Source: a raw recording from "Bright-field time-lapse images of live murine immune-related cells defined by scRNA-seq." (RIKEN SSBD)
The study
The depositors filmed single live mouse cells, isolated them with an automated cell picker and assigned each cell's type by single-cell RNA sequencing. One set covers three lines (T cell, leukemia, hematopoietic progenitor), apparently imaged as a mixture (inferred from the file name); another covers primary blood CD4+ T, CD8+ T and B cells.

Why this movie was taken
It is one of many single-cell recordings in a collection pairing label-free images with sequencing-defined types; it was not chosen for any event. This cell was assigned to the hematopoietic progenitor line. Greyscale bright field, Nikon Ti2-E inverted microscope, 20x objective, one focal plane, single panel. Brightness is optical contrast and depends on focus; there is no reporter. 30 frames, 1 min apart, 0 to 29 min. The field is 32 x 32 µm, enlarged 4x to 0.08 µm per pixel, with fixed contrast and no averaging. The crop appears re-centred on the cell (inferred), so travel cannot be measured. No treatment is recorded; medium, temperature and substrate are unknown.

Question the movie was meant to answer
What do the outline, size and internal texture of this cell look like over 29 min, and do they change?

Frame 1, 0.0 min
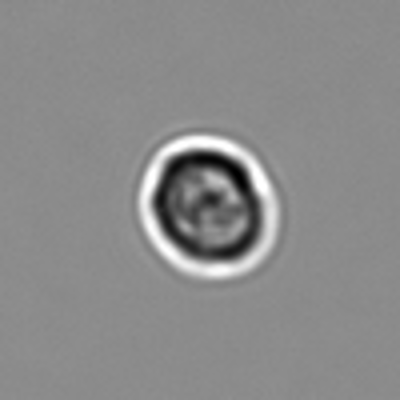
The subject is a single mouse cell assigned by sequencing to a hematopoietic progenitor line, a type that usually grows loosely attached or in suspension. In such progenitors a large nucleus typically fills much of the cell, leaving a thin shell of cytoplasm with mitochondria and vesicles. An actomyosin cortex under the membrane holds the cell round by balancing its tension against internal pressure, and local differences in cortical tension deform the outline (PMC6080608). With no reporter or recorded treatment, the movie asks how far outline, size and internal texture vary in an unperturbed cell over half an hour.

At the start the cell is compact and apparently intact, about 8.3 by 9.7 µm across inside its bright rim, with the continuous, strongly refracting edge expected of a rounded cell. It is not a perfect sphere: the body is slightly elongated, and shallow corners, flatter stretches and a slight hollow on one flank suggest that cortical tension is uneven, though weak adhesion could do the same. No spread lamella, large bleb or cleavage furrow is visible. The mottled interior, with a dark central patch, probably reflects nucleus and organelles overlapping in one focal plane; the nuclear boundary cannot be picked out, so cell-cycle stage remains open.

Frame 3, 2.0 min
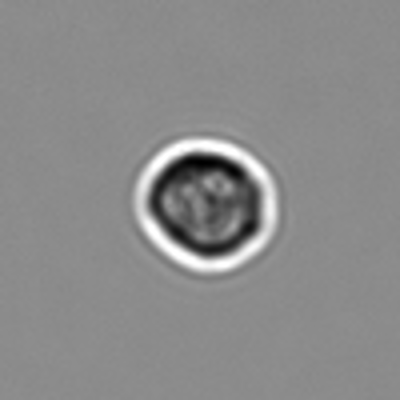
The cell remodels its outline minute by minute, which points to a cortex under shifting tension or to a body that rolls and shows new profiles. One flank is slightly indented at the start. By 1 min that flank bulges outward and the body is egg-shaped, at nearly the same projected size. By 2 min the cell is more angular, with flat stretches meeting at blunt corners; it has shortened by almost a tenth along its former long axis while widening only slightly across it, so its projected area falls by about 8%. A minute is too short for such a loss of volume to be the likely cause. The cell has more probably become taller or tilted, and a focus change may contribute because the rim is also sharper. In other white-cell lineages, local myosin contraction and actin assembly reshape the margin on this timescale, but shape alone does not prove active contraction here.

The contents also rearrange: the dark central patch persists at 1 min but is smaller and weaker at 2 min, when a small ring-like body, possibly a vesicle, lies beside it. Organelle movement, rotation or a slight focus shift could each do this. The margin softens along one side at 1 min and is sharp again at 2 min, so I do not read it as a protrusion.

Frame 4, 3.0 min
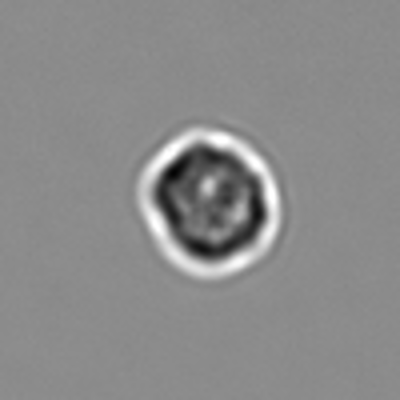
The cell pushes out or relaxes at one end while the rest of its margin stays compact, so the cortex is still being remodelled locally. Over this minute the rounded side opposite the blunt pole draws into a corner, flanked by a shallow dent, and the body lengthens by roughly a tenth along that axis without clearly narrowing across it. Local actin assembly, or a weak stretch of cortex yielding to internal pressure, could produce such a corner. The slightly larger profile probably means mild flattening or tilting rather than growth, which would be too slow. The edge is also less contrasted and more uneven, so a focus or height change may contribute.

The contents change again: the ring-like body is no longer recognisable, and a compact bright spot with several dark spots beside it occupies the middle. If the ring was a vesicle, it may have moved or left focus; nothing here shows fusion or release. Such short-lived texture is a poor guide to organelle identity.

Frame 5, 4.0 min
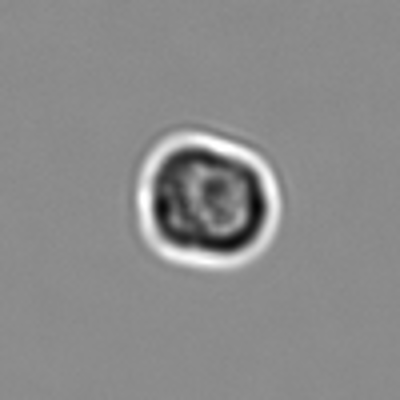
The cell probably turns in the plane by about 30 to 40° over this minute while its corner rounds off, so the corner was a short-lived deformation rather than the start of a stable protrusion. The long axis swings by about 30°, yet the body keeps almost the same length, width and projected area. Its outline and the main internal markings match the previous minute much better when the cell is imagined turned back by that amount. The cell has therefore not clearly pulled its extension in; what is lost is the sharpness of the corner, probably because cortical tension or local actin assembly evened out there. Some tilting could add to this. One flank is now flat to slightly hollow, with a faint inward kink in the margin on the opposite side. These are too shallow to call a cleavage furrow.

The interior now looks divided into a large rounded region to one side, partly outlined by a brighter rim and holding a dark spot, and a narrower, streaked zone beside it. This could be an off-centre nucleus with a nucleolus, next to organelle-rich cytoplasm, but that is a guess: the margin is also crisper and more even, so a focus shift may have brought out this pattern.

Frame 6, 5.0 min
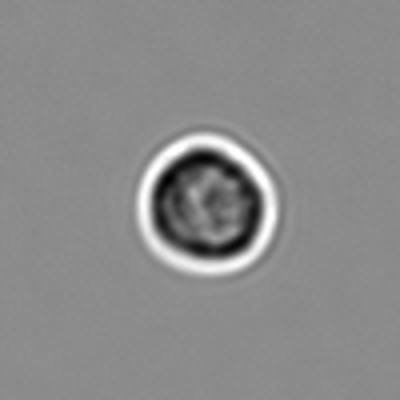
The cell rounds up over this minute, suggesting that cortical tension has become more even around its circumference. The hollow flank fills out to a nearly straight facet beside a blunt corner, and the faint kink opposite it is smoothed into a continuous curve. Length and width are now almost equal, with no clear change in overall size, so the cell has redistributed its contents rather than swollen or shrunk. The loss of the kink within a minute argues against an early cleavage furrow. Relaxation of local contraction would explain this, but a tilted cell turning a rounder profile toward the lens remains possible.

The two-part interior persists in weaker form: a pale ridge still separates a streaked zone from the larger region, whose dark spot is fainter and less compact. That continuity makes a real internal structure somewhat more likely than a one-frame focus effect, though it does not establish that the larger region is the nucleus.

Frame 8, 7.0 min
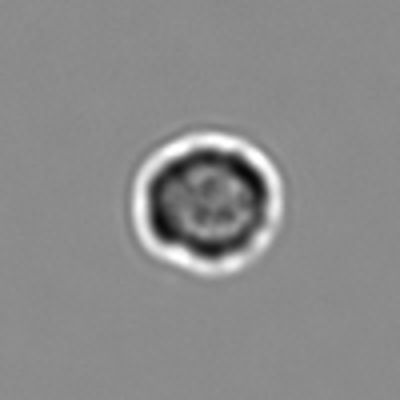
The cell loses its rounded form within a minute, so the even cortical tension suggested at 5 min was only a pause. By 6 min it is angular, with nearly straight or slightly hollow facets between blunt corners, one of which juts out. By 7 min that corner has been absorbed, and the cell is broader, its projected area about 7% larger, with a finely scalloped margin and one shallow notch. Several small patches of cortex are probably contracting or yielding at once, perhaps with low ruffles or tiny blebs; mild flattening explains the larger area better than growth. The rim is also uneven in contrast, as at 3 min, so membrane folds at different heights or a focus change could exaggerate both the scalloping and the size. The notch is shallow and lacks a clear partner opposite, so it is not evidence of division.

Inside, the two dark patches flanking a pale arch at 6 min match the dark spot, pale ridge and streaked zone of 5 min if the cell turned by about 40° in the plane. The two-part layout therefore probably outlasts one turn, as a real internal structure would. By 7 min it has given way to smaller dark spots within a rounded, pale-edged region and cannot be followed, so a nucleus-cytoplasm boundary remains unproven.

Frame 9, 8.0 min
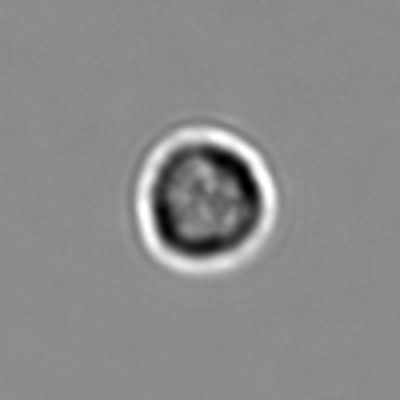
The cell smooths its margin and rounds up again, so the scalloping and notch at 7 min were short-lived deformations. Over this minute the notched stretch fills out into a continuous curve, and the cell narrows by almost a tenth along its former long axis while widening by a few percent across it. Probably the small patches of uneven cortical tension evened out, drawing any low ruffles or blebs back into the surface. The profile is still not circular: two flatter flanks remain, and one side ends in a blunt corner. The loss of the notch further weakens any case for division. The rim is also softer, with a more distinct outer fringe, so a height or focus change may have hidden fine folds and contributed to the apparent smoothing.

Inside, the paired dark spots and their pale-edged surround give way to one small dark spot among pale patches and streaks. Organelle movement or rotation could do this, but so could the focus change, and no nuclear boundary can be followed over this minute.

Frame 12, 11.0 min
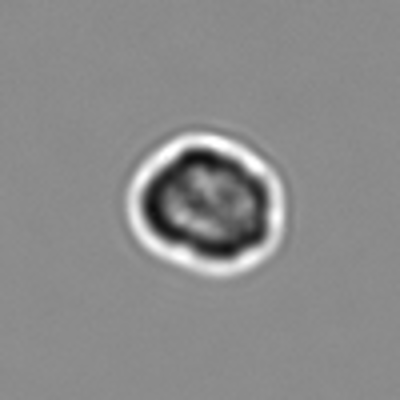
The cell bends its surface more strongly than before, going from nearly round to an oblong, lobed body, probably as several patches of cortex contract while the stretches between them yield to internal pressure. The change comes in steps: a small corner juts from one flank at 9 min and is smoothed away by 10 min. Within the last minute the cell lengthens by about a fifth along one axis, from 8.7 to 10.5 µm, narrows by about a tenth across it, and several shallow dents appear. Most of this is redistribution of contents. The projected area also rises by about 8%, which suggests mild flattening or tilting rather than growth. Two dents lie roughly opposite each other, but others interrupt the margin and the pair runs obliquely to the long axis, so this does not look like a cleavage furrow. Rolling could expose dents already present on another face, though repeated corners and dents fit active cortical remodelling better.

The interior shifts from a dark central bar to a bright spot beside a dark patch, then to pale streaks separating darker areas. Nothing can be followed as a nucleus.

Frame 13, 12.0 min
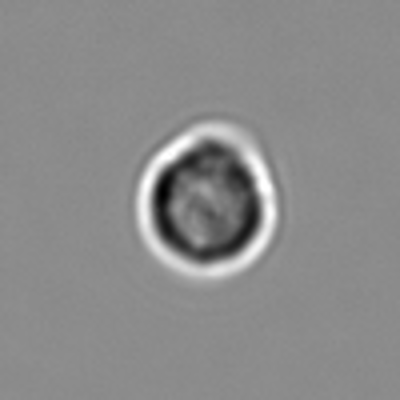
The cell gathers its deformation into one blunt bulge, changing from a many-dented body to a pear shape. Most of the dents from 11 min have filled out into a smooth, rounded base, while the opposite end tapers to a broad cap between two flattened or slightly hollow shoulders. The cell is roughly a tenth longer toward this cap and about a tenth narrower across it, with little change in projected area, so it has redistributed its contents rather than grown. Probably the cortex contracts around the body and pushes cytoplasm into a weaker patch, as in a broad bleb, or actin assembly pushes that end out. The cap's rim is fainter and softer, so it may be thin or lie at a different height. Rolling could also present a new profile.

Inside, the bold pale streaks give way to finer, more even mottling in the wide body, with darker patches near the base of the bulge. A nucleus kept in the body with cytoplasm in the cap would fit, but that is a guess. The loss of the opposed dents further argues against a furrow.

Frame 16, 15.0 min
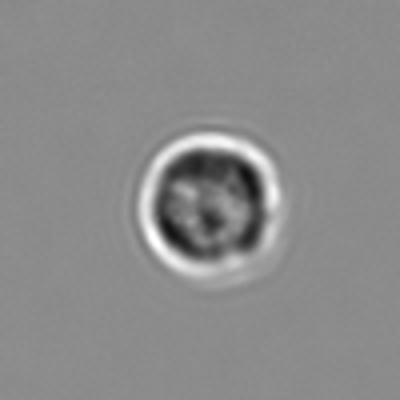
The cell loses its broad cap and shows a sharper bulge elsewhere, so weak or pushing patches of cortex come and go, or travel, around its surface. By 13 min the capped end is rounded, and a knob about half the cell's width at its base stands out about 70° further around the margin, pinched by two notches and reaching about 1.6 µm beyond the former outline. It could be a new bleb or the same bulge displaced; one-minute sampling cannot tell. By 14 min it has shrunk to a blunt corner, and by 15 min the body is nearly round. This resembles a bleb filling with cytoplasm, then being drawn back by rebuilt cortex: in other cells blebs expand in 10 to 30 s and retract over 1 to 2 min (PMC4632591). Actin-driven pushing or rolling remains possible.

A faint crescent appears beside the margin at 14 min and lies roughly 40° further around it at 15 min, beside a small notch, while the interior stays nearly in place. It may be a thin fold or shallow bleb at another height, though defocus could contribute.

Inside, a pale ring surrounds a dark centre at 14 min; the centre persists as the ring breaks up. A nucleus with a nucleolus is possible but unproven.

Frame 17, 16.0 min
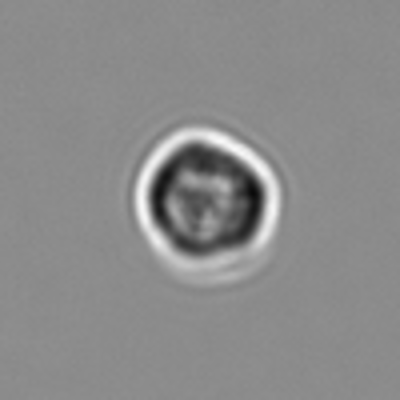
The cell keeps a thin shelf of surface beyond its main body and spreads it further around one side, while the rest of the cortex pulls into facets. The crescent beside the margin at 15 min now spans a broader arc, reaches about 1 µm beyond the body and contains a faint second line. At one end the main rim has closed and the small notch has gone, so the shelf seems to have shifted along the margin. A shallow bleb with no visible organelles, or a low actin-rich ruffle, would fit. Its persistence while the opposite rim stays crisp makes a general focus error less likely, though rotation could carry a fixed fold around the edge.

The body turns from nearly round to roughly five-sided without a clear change in size, probably from renewed uneven cortical tension. The dark central spot has faded into a greyer patch framed by pale ones, which weakens the nucleolus reading.

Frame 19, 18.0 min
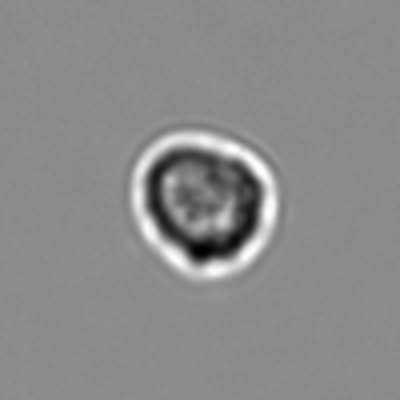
The cell takes the thin shelf back into its body and then bends the surface again, so the shelf was a short-lived bleb or ruffle rather than the start of spreading. By 17 min no outer line remains and a crisp, continuous rim encloses a body with blunt facets. Reassembled cortex probably drew the membrane in, although rotation could have carried a fold out of view. By 18 min the rim is finely uneven, and a small pointed corner with a very dark base has formed in the sector where the shelf had been, next to a nearly straight flank. Local actin pushing or cortical yielding could form it; the dark base may be a fold refracting light rather than dense contents. Overall size is little changed and there is no opposed furrow.

Inside, separate dark spots at 17 min give way to a pale, rounded, off-centre region beside a darker, streaked zone. This recalls the layout at 4 min, but the nucleus still cannot be followed.

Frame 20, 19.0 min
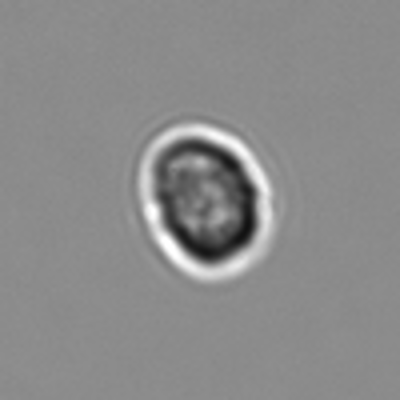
The cell squeezes itself from a blunt, slightly elongated body into a smooth oval, probably because its cortex contracts more strongly around its waist than at its ends. Over this minute it narrows by about 15% across one axis, to roughly 7.9 µm, and lengthens by about 6% along the other. The projected area is about 4% smaller, which more likely means that the cell has become taller or tilted than that it has lost volume. The dark-based corner from 18 min has been absorbed into a blunt, tapered end, so it was another short-lived fold or push. A small turn in the plane may accompany the squeeze, and out-of-plane rolling could also present this narrower profile.

Shallow kinks now lie roughly opposite each other on the two long flanks, near mid-length. This position suits a furrow better than the earlier dents did, but both kinks are slight and could be corners between contracting patches; only persistence and deepening would support division.

Inside, the off-centre pale region gives way to finer, scattered mottling, so that layout again proves transient.

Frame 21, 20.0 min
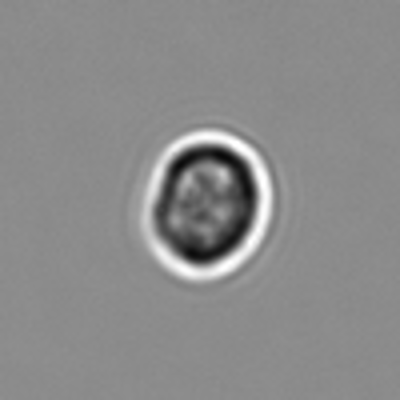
The cell mostly turns in the plane over this minute, by about 40°, while its oval shortens and smooths. The long axis swings by that angle, the whole outline closely matches the previous minute once turned back, and the internal mottling fits best after a similar turn, though more weakly. The hollow on one flank has also shifted in the same direction, as a feature carried by the body would. The cell shortens by about 6% with its width unchanged near 8 µm, so the contraction around its waist has not visibly eased. The projected area falls by a further 4%, probably from tilting or a taller shape rather than loss of volume. The rim is darker and more even around most of the cell, so a small height or focus change may add to the smoothness and the smaller profile.

Of the two opposed kinks at 19 min, one has filled out into a continuous curve. The other side still bends, now as a shallow hollow beside a blunt corner. Losing one partner within a minute argues against a furrow.

Inside, the mottling stays fine, with pale patches now flanking a darker band at one end, but still no traceable nucleus.

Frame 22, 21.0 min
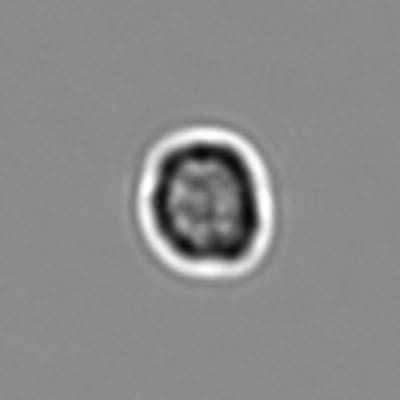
The cell turns back in the plane by roughly 30° and becomes boxier and slightly larger in profile. Its long axis swings back, and both the outline and the internal pattern match the previous minute well once turned by that amount. The tapered pole of the oval is therefore probably the prominent corner that now ends a broad, very slightly hollow facet, not a pole that flattened in place. On top of the turn, the cell widens and its projected area rises by about 7%, recovering what it had lost over the previous two minutes. Mild flattening or a change of tilt would explain that better than growth, and a focus change could contribute. The new facet and corners suggest that cortical tension is again uneven around the pole. The shallow hollow lies at an end rather than the waist, so it does not suggest a furrow. What turns the cell is not shown; loose attachment with medium flow, or pulling by weak contacts, are both possible.

Inside, pale patches ring a greyer, streaked middle. Because much of this pattern carries over after the turn, it probably reflects real internal structure, perhaps organelles around a nucleus, but no nuclear boundary is clear.

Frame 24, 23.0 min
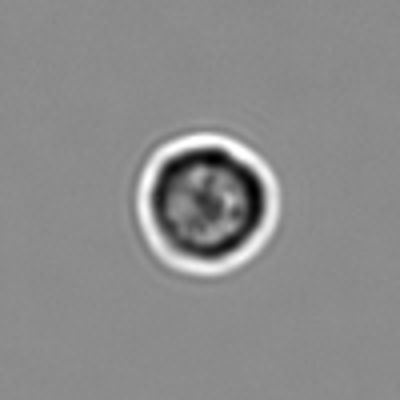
The cell rounds up quickly and then stays round, probably because tension in its cortex evens out around most of the circumference. The main change comes within the first minute: the body shortens by about 7% along its former long axis and widens by a similar amount across its narrowest direction, while its projected area falls by about 4%. The hollow facet at the pole fills out, again arguing against a furrow.

Small-scale remodelling continues on this rounder body. At 22 min one flank has a nearly straight facet ending in a blunt corner. By 23 min that corner is rounded off, and a small notch interrupts the former facet. Local contraction or a membrane fold could form it; rolling could also bring one into profile.

Inside, a compact dark spot appears near the centre at 22 min and becomes a broader grey patch at 23 min, beside a bright area and a smaller dark spot. Part of the pattern carries over between these minutes, with at most a slight turn of the cell. A nucleolus or clustered organelles are possible, but the changing detail establishes neither, and a small focus change could contribute.

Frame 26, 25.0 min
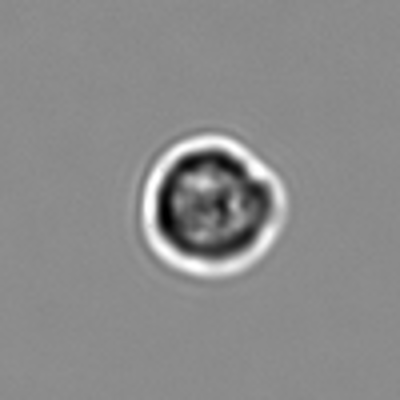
The cell pushes out a new rounded bulge, so the calm of 22 to 23 min was another pause. At 24 min the notch is gone, a nearly straight facet lies in its place, and the body is a few percent longer along one direction. The internal pattern matches that of 23 min best if the cell turned by about 80° in the plane, so the facet may be a different stretch of margin rather than the notch opened out. Within the next minute a broad bulge about half the cell's width rises by roughly 0.6 µm, with a sharp notch at one shoulder and only a faint kink at the other. The interior stays nearly in place during this minute, so the bulge is probably a real outgrowth and not a lobe turned into view. Its rim is fainter and its edge greyer than elsewhere, while the rest of the margin stays crisp, which suggests a thinner or higher-lying lobe.

As at 13 min, a bleb driven by internal pressure through weakened cortex is probable, although actin pushing could also produce it. The deep notch lacks an equal partner, so it is not a furrow.

Inside, the central dark patch branches at 24 min, then narrows to a streak beside a bright spot near the bulge; neither can be assigned to an organelle.

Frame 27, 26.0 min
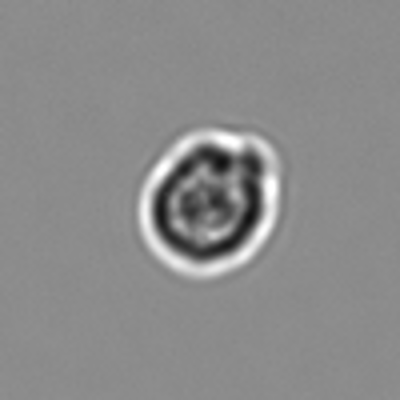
The cell keeps its bulge but narrows it into a knob, now pinched at both shoulders and roughly 30 to 40° further around the margin. The bulge and its sharp notch shift together, but the internal pattern turns much less, by perhaps 10 to 15°, so turning of the whole cell in the plane does not readily explain the shift. The bleb has more probably moved sideways along the surface, its cortex rebuilding behind while membrane detaches ahead, as in the circling blebs known from other rounded cells, or a fresh bulge has risen beside the old one; one-minute sampling cannot separate these. The second shoulder's faint kink has become clearer, probably because cortex is tightening around the base. The knob's rim stays fainter than its neighbours, still suggesting a thin or higher-lying lobe.

The body is also longer toward the knob and narrower across it, with a straightened flank, so uneven cortical tension involves more than the bleb. The two notches bracket a small knob, not the waist, so this is not division.

Inside, a broken pale ring surrounds a grey centre with dark patches, resembling 14 min. A nucleus with nucleoli is possible, but the ring follows the margin, so defocus could contribute.

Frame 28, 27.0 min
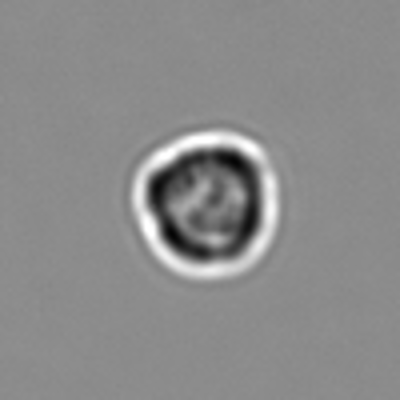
The cell draws its knob back into the body within a minute, completing another bulge-and-recovery cycle like that at 13 to 15 min. The sharp notch has filled out and the former knob site is now a blunt shoulder with only a slight kink, probably because rebuilt, contracting cortex pulled the membrane in. The body shortens by about 7% along the knob's axis and widens by about 15% across it. Most of this is redistribution of contents; the projected area also rises by about 5%, more likely from mild flattening, tilting or focus than from growth.

A broad, low lobe now rises from the flank that was straight at 26 min, between a flattened stretch and a shallow kink. It lies about a third of the way around the margin from the old knob, so a fresh weak patch of cortex is more likely than the same bleb travelling on, though a large turn between frames could also put it there.

Inside, the broken pale ring gives way to an oblique pale streak among separate dark spots, so that ring is not confirmed as a nuclear boundary.

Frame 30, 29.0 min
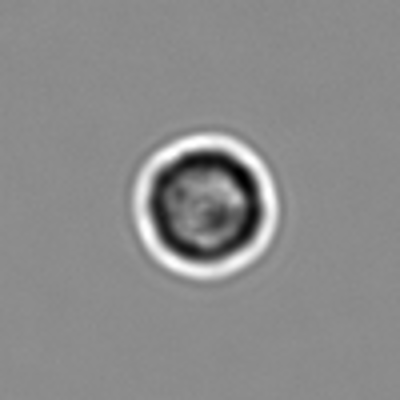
The cell rounds up within a minute and stays nearly round, probably because cortical tension has evened out and pulled the last lobe in. By 28 min that lobe and its kink have merged into a smooth curve, leaving only a small blunt peak elsewhere on the margin. By 29 min the peak too is absorbed and the outline has faint facets, so low-level remodelling continues. Overall size barely changes. Rolling could contribute.

Inside, a dark patch beside a bright area persists from 28 to 29 min, off-centre, while a smaller dark spot becomes distinct across from it. This is steadier than most earlier texture, but two frames cannot identify a nucleolus or organelle cluster.

Over the half hour, the cell's outline repeatedly bulges, facets and recovers within minutes, with no sustained growth, lasting spreading or division. That fits a living cell with an active cortex, though neither myosin nor actin was observed directly.

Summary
A cell in suspension or weakly attached generally keeps its shape by balancing tension in the actomyosin cortex against internal pressure. This cell, sequenced as hematopoietic progenitor line, behaves as if that balance shifts locally every minute or so, while the whole body also turns. It begins slightly elongated, becomes angular or lobed, and repeatedly returns toward a rounder form (5, 8, 15, 22 to 23 and 29 min). Between these pauses it becomes scalloped at 7 min, many-dented at 11 min and pear-shaped at 12 min. A knob stands out at 13 min and is gone by 15 min. A thin shelf borders the body from 14 to 16 min and is gone by 17 min. The cell narrows to an oval at 19 min and turns boxier at 21 min. Another bulge rises at 25 min, narrows at 26 min and is drawn in by 27 min. In several intervals (3 to 4, 5 to 6, 19 to 20 and 20 to 21 min) outline and contents shift together by about 30 to 40°, so part of the apparent reshaping is in-plane turning; a turn of about 80° is likely at 23 to 24 min. Blebbing with cortical repair probably explains the knobs; actin-driven pushing could contribute. Opposed kinks never deepen into a furrow, and no spreading lasts.

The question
The movie answers the question partly. Outline is answered clearly at one-minute resolution: it changes repeatedly and reversibly, as shown by 0, 7, 16, 21 and 29 min. Projected size is also fairly clear: a circle of equal area would be about 9.0 µm across (8.6 to 9.3), with swings of up to 8% between minutes. The area averages about 5% more after the first 7 min, but larger profiles tend to go with a weaker rim, so height or focus may explain this. Volume is unknown because height was not measured. Internal texture changes within a few minutes, but much of it carries over between some consecutive frames, best at 4 to 5 min and, once a turn is allowed for, 5 to 6 min. No nucleus can be followed throughout. One cell cannot show what is typical. Three other recordings of the progenitor line also bend and bulge, more strongly, with larger profiles and tails in some; a leukemia cell extends knobs too, while one T-line cell keeps a mostly smooth outline and dark spots that can be followed. Such bulging is therefore not special to this cell, and these few recordings cannot say whether it separates the lines.

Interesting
1. The cell raises and withdraws knobs within about two minutes (13 to 15 and 25 to 27 min). This fits pressure-driven blebs repaired by new cortex, which in other cells expand in 10 to 30 s and retract over 1 to 2 min (PMC4632591). I am moderately confident; faster imaging of labelled membrane, F-actin and myosin, with and without myosin inhibition, would test it.

2. Surface features shift around the margin by different amounts from the contents. The knob moves 30 to 40° at 25 to 26 min while the interior turns perhaps 10 to 15°, and the shelf shifts about 40° at 14 to 15 min while the interior stays nearly in place. Travelling blebs or ruffles, or new ones arising beside the old, fit better than fixed features on a turning cell. Confidence is low to moderate. Sampling every few seconds, with surface beads and a nuclear label, would separate cortical travel from rotation.

3. The cell returns to a rounder form between deformations, perhaps because cortical tension alternates between even and uneven states. The pauses are clear, but any regular rhythm is unproven and rolling could mimic some of them. Volumetric imaging of many cells with a myosin reporter, for hours, would test whether rounding follows changes in myosin and whether it varies with cell type or stress.

